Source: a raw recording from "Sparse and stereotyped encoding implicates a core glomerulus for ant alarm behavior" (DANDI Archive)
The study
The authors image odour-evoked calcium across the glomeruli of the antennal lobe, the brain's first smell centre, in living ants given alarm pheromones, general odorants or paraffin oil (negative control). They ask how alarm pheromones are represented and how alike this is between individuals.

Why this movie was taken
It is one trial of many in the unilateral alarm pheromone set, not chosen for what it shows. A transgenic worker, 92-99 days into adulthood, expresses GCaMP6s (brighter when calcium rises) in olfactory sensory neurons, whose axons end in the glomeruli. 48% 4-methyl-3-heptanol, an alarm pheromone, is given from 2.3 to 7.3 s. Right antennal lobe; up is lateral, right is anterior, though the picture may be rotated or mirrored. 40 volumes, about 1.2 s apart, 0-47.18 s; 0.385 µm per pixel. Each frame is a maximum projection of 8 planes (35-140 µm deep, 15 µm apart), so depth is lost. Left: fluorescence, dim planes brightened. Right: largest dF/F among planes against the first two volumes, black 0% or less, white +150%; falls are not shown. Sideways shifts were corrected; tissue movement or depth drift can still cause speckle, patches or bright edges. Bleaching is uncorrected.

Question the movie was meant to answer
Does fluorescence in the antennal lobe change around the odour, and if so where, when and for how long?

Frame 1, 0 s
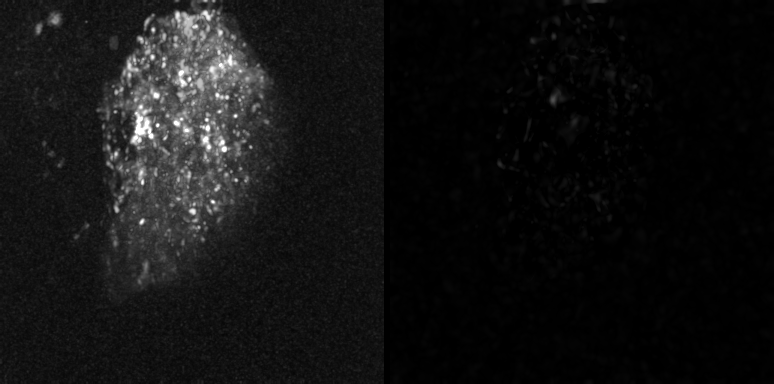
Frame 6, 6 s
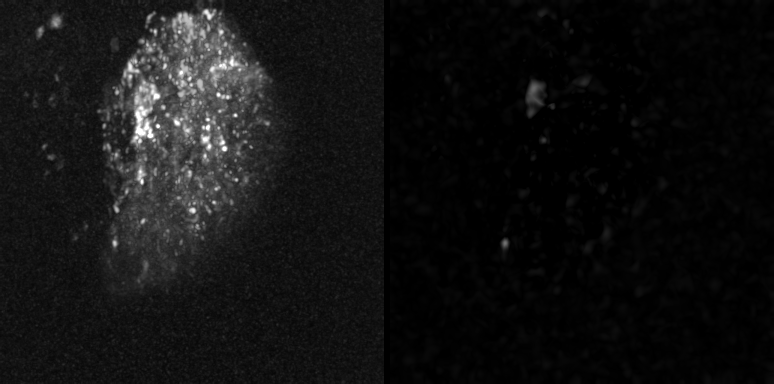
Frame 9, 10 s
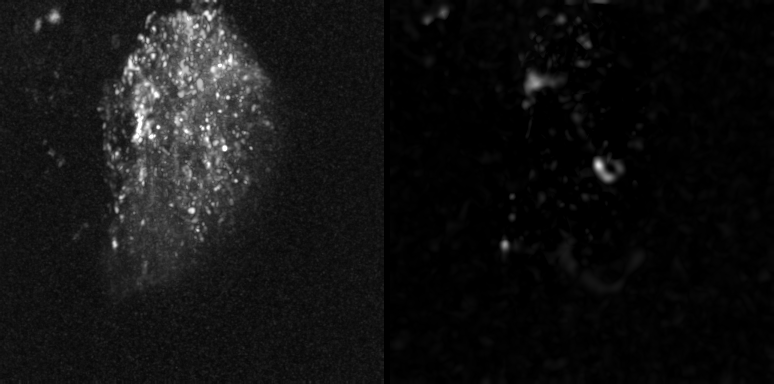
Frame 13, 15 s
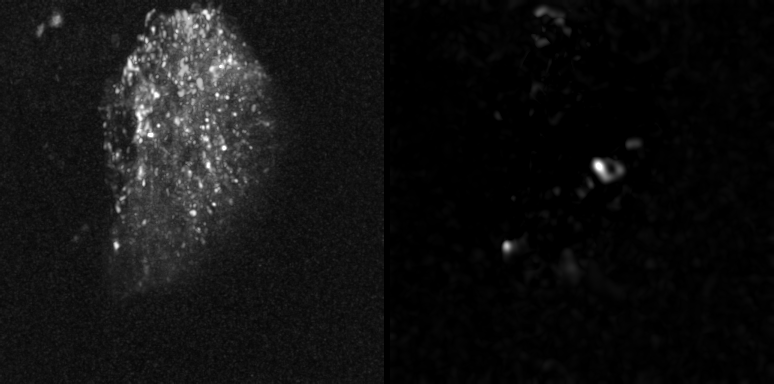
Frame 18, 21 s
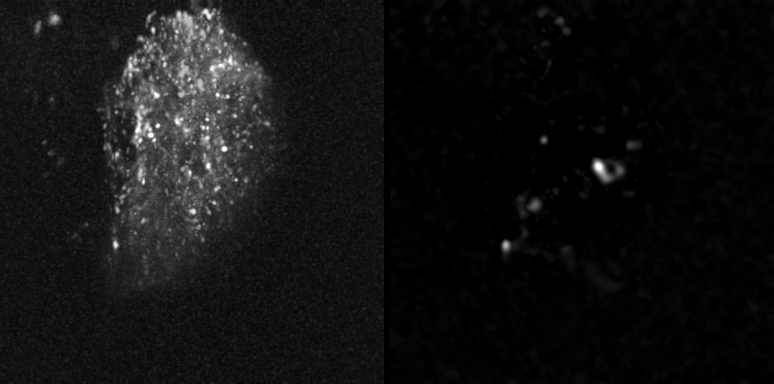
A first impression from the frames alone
Two inputs to one pheromone are staggered by about two volumes and have different time courses. Frames: the first patch is absent at 5 s, is abruptly clear at 6 s and holds through 8 s; the ring begins only at 8 s and keeps growing. Both onsets come before widespread speckle. One antenna is exposed to one pulse, so air delivery alone should not easily separate them. Inference: the receptor types may differ in threshold, kinetics or sensillum access, giving an early and a late channel for one alarm compound. The notes say 6-methyl-5-hepten-2-one drives the first site but not the ring, which fits different tuning.

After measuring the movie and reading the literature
One alarm scent activates two sites in sequence
In both trials examined from one ant, a five-second puff of an alarm pheromone brightened one small site in the smell centre about two to four seconds before a second site, but the cause is untested: the scent's delivery was not measured, and the same early site could not be matched in two other ants.

Odour identity in an insect antennal lobe is carried by which glomeruli respond; when each responds is a second possible code. The claim was that two sites answer one puff of 4-methyl-3-heptanol about two volumes apart, through an early and a late receptor channel.

Tests that would decide the cause could not be run: no paraffin-oil trial, measured odour profile, dose series in this ant or single-plane data was available. The mechanism is untested.

The order itself is seen in 2 of 2 trials of this ant. In the main movie patch A is at baseline at frame 5 and clear at frame 6, while the ring is at zero until frame 8; half-rise is 5.5 and 9.3 s. In the repeat it is 6.5 and 8.7 s. A scan without preset sites finds the same order, frames 6 and 8, then 5 and 8, and moving the discs never reverses it. Both sites are visible in fluorescence. Could processing make it? A sideways shift gives at most 8.5%, against 25-34% observed, and the lag exceeds one volume, so plane order cannot. The maximum projection hides depth drift, which is only partly excluded.

Several measurements go against a wider reading. The lag differs between the two trials, and in the repeat reverses at the 80% threshold in dF/F, though not in fluorescence. A is transient in the main movie but sustained in the repeat, where speckle begins before A. In two other ants at this dose A is matched in neither: one has an early lateral patch about 22 µm from the predicted place, one volume ahead of the ring in the blind scan, and the other has no signal there. Position scaling is crude, so this is absence of a match, not proof of absence.

The same ant's response to 12% 6-methyl-5-hepten-2-one drives A strongly at 4.4 s and leaves the ring silent, so I infer two differently tuned inputs. Fly receptor latencies are milliseconds and substances reach the antenna with different profiles, so unequal thresholds on a slowly rising concentration is the simplest account. A trace impurity or residue exciting A first is a serious rival.

The source paper was not read. The nearest opened paper shows fast and slow calcium responses in fly receptor neurons; the laboratory's follow-up plots glomerular time courses without, in the passages read, comparing onsets. What remains new is a lag of seconds between two sites, in one ant.

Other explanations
1. Trace odorant first (impurity, or residue of another odour in the shared manifold). For: A responds strongly and earlier (4.4 s) to 6-methyl-5-hepten-2-one, only weakly here; odours share one manifold (same-lab Methods); A not matched in other ants. Against: 2 of 2 trials; stock at least 99% pure, which does not exclude a trace. About 0.3.
2. Valve, airflow or solvent response at A. No control could be opened. Against: A is much larger to the other odour; the lab checks paraffin for a flat baseline. About 0.07.
3. Network effect: early presynaptic inhibition delays the ring. For: ring dip, z -2.4 at frame 6, main movie. Against: near noise, absent in the repeat (z +0.1). About 0.08.
4. Movement, depth drift, plane order or projection. Against: shift test, frame correlation, lag over one volume. Depth drift cannot be fully tested in a projection. About 0.05.
5. Spontaneous activity at A. Against: on at 5.5 and 6.5 s in 2 of 2 trials, and 4.4 s with the other odour. About 0.05.

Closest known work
Nearest: PMC5696509 (opened, passages): Drosophila receptor neurons show fast and slow calcium responses depending on the neuron-odorant combination, with delivery measured by photoionisation. Same kind of finding; species, odorants and measured stimulus differ.
PMC11265976 (opened): same laboratory, species, indicator, compound and dose; plots time courses of alarm-responsive glomeruli. No onset comparison in the passages read.
What is left as new: a lag of seconds between two sites for one alarm compound in one ant.
PMC6147046 (opened, passages): fly first-spike latencies, 3-55 ms by dose; much shorter.
PMC6397951 (opened, passages): glomerulus-specific latencies within about 150 ms in mouse bulb interneurons.
PMC9941220 (opened, passages): alarm compounds and behaviour; no glomerular imaging there.
PMC13733831 (opened; short text, no match).

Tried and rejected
My first draft counted another ant (rec_16000878) as a repeat; a predicted-position test does not support matching its early patch to A, so that claim is withdrawn. Its lag there also depends on the measure (2.0 s dF/F, 3.1 s fluorescence, one volume in the blind scan). The early patch beside the ring in rec_16005003 (4.6 s) has lobe-corrected z +5.3 to +2.9 at frames 5-8 with a peak of 6.9, near zero from frame 9; the blind scan does not list it separately, so not counted. Rejected: lateral shift; plane order; abrupt end of A at frame 12 as a switch-off (fluorescence decays smoothly); transient A as a rule. Not testable: dose dependence. Small nub by the ring: not significant in fluorescence.

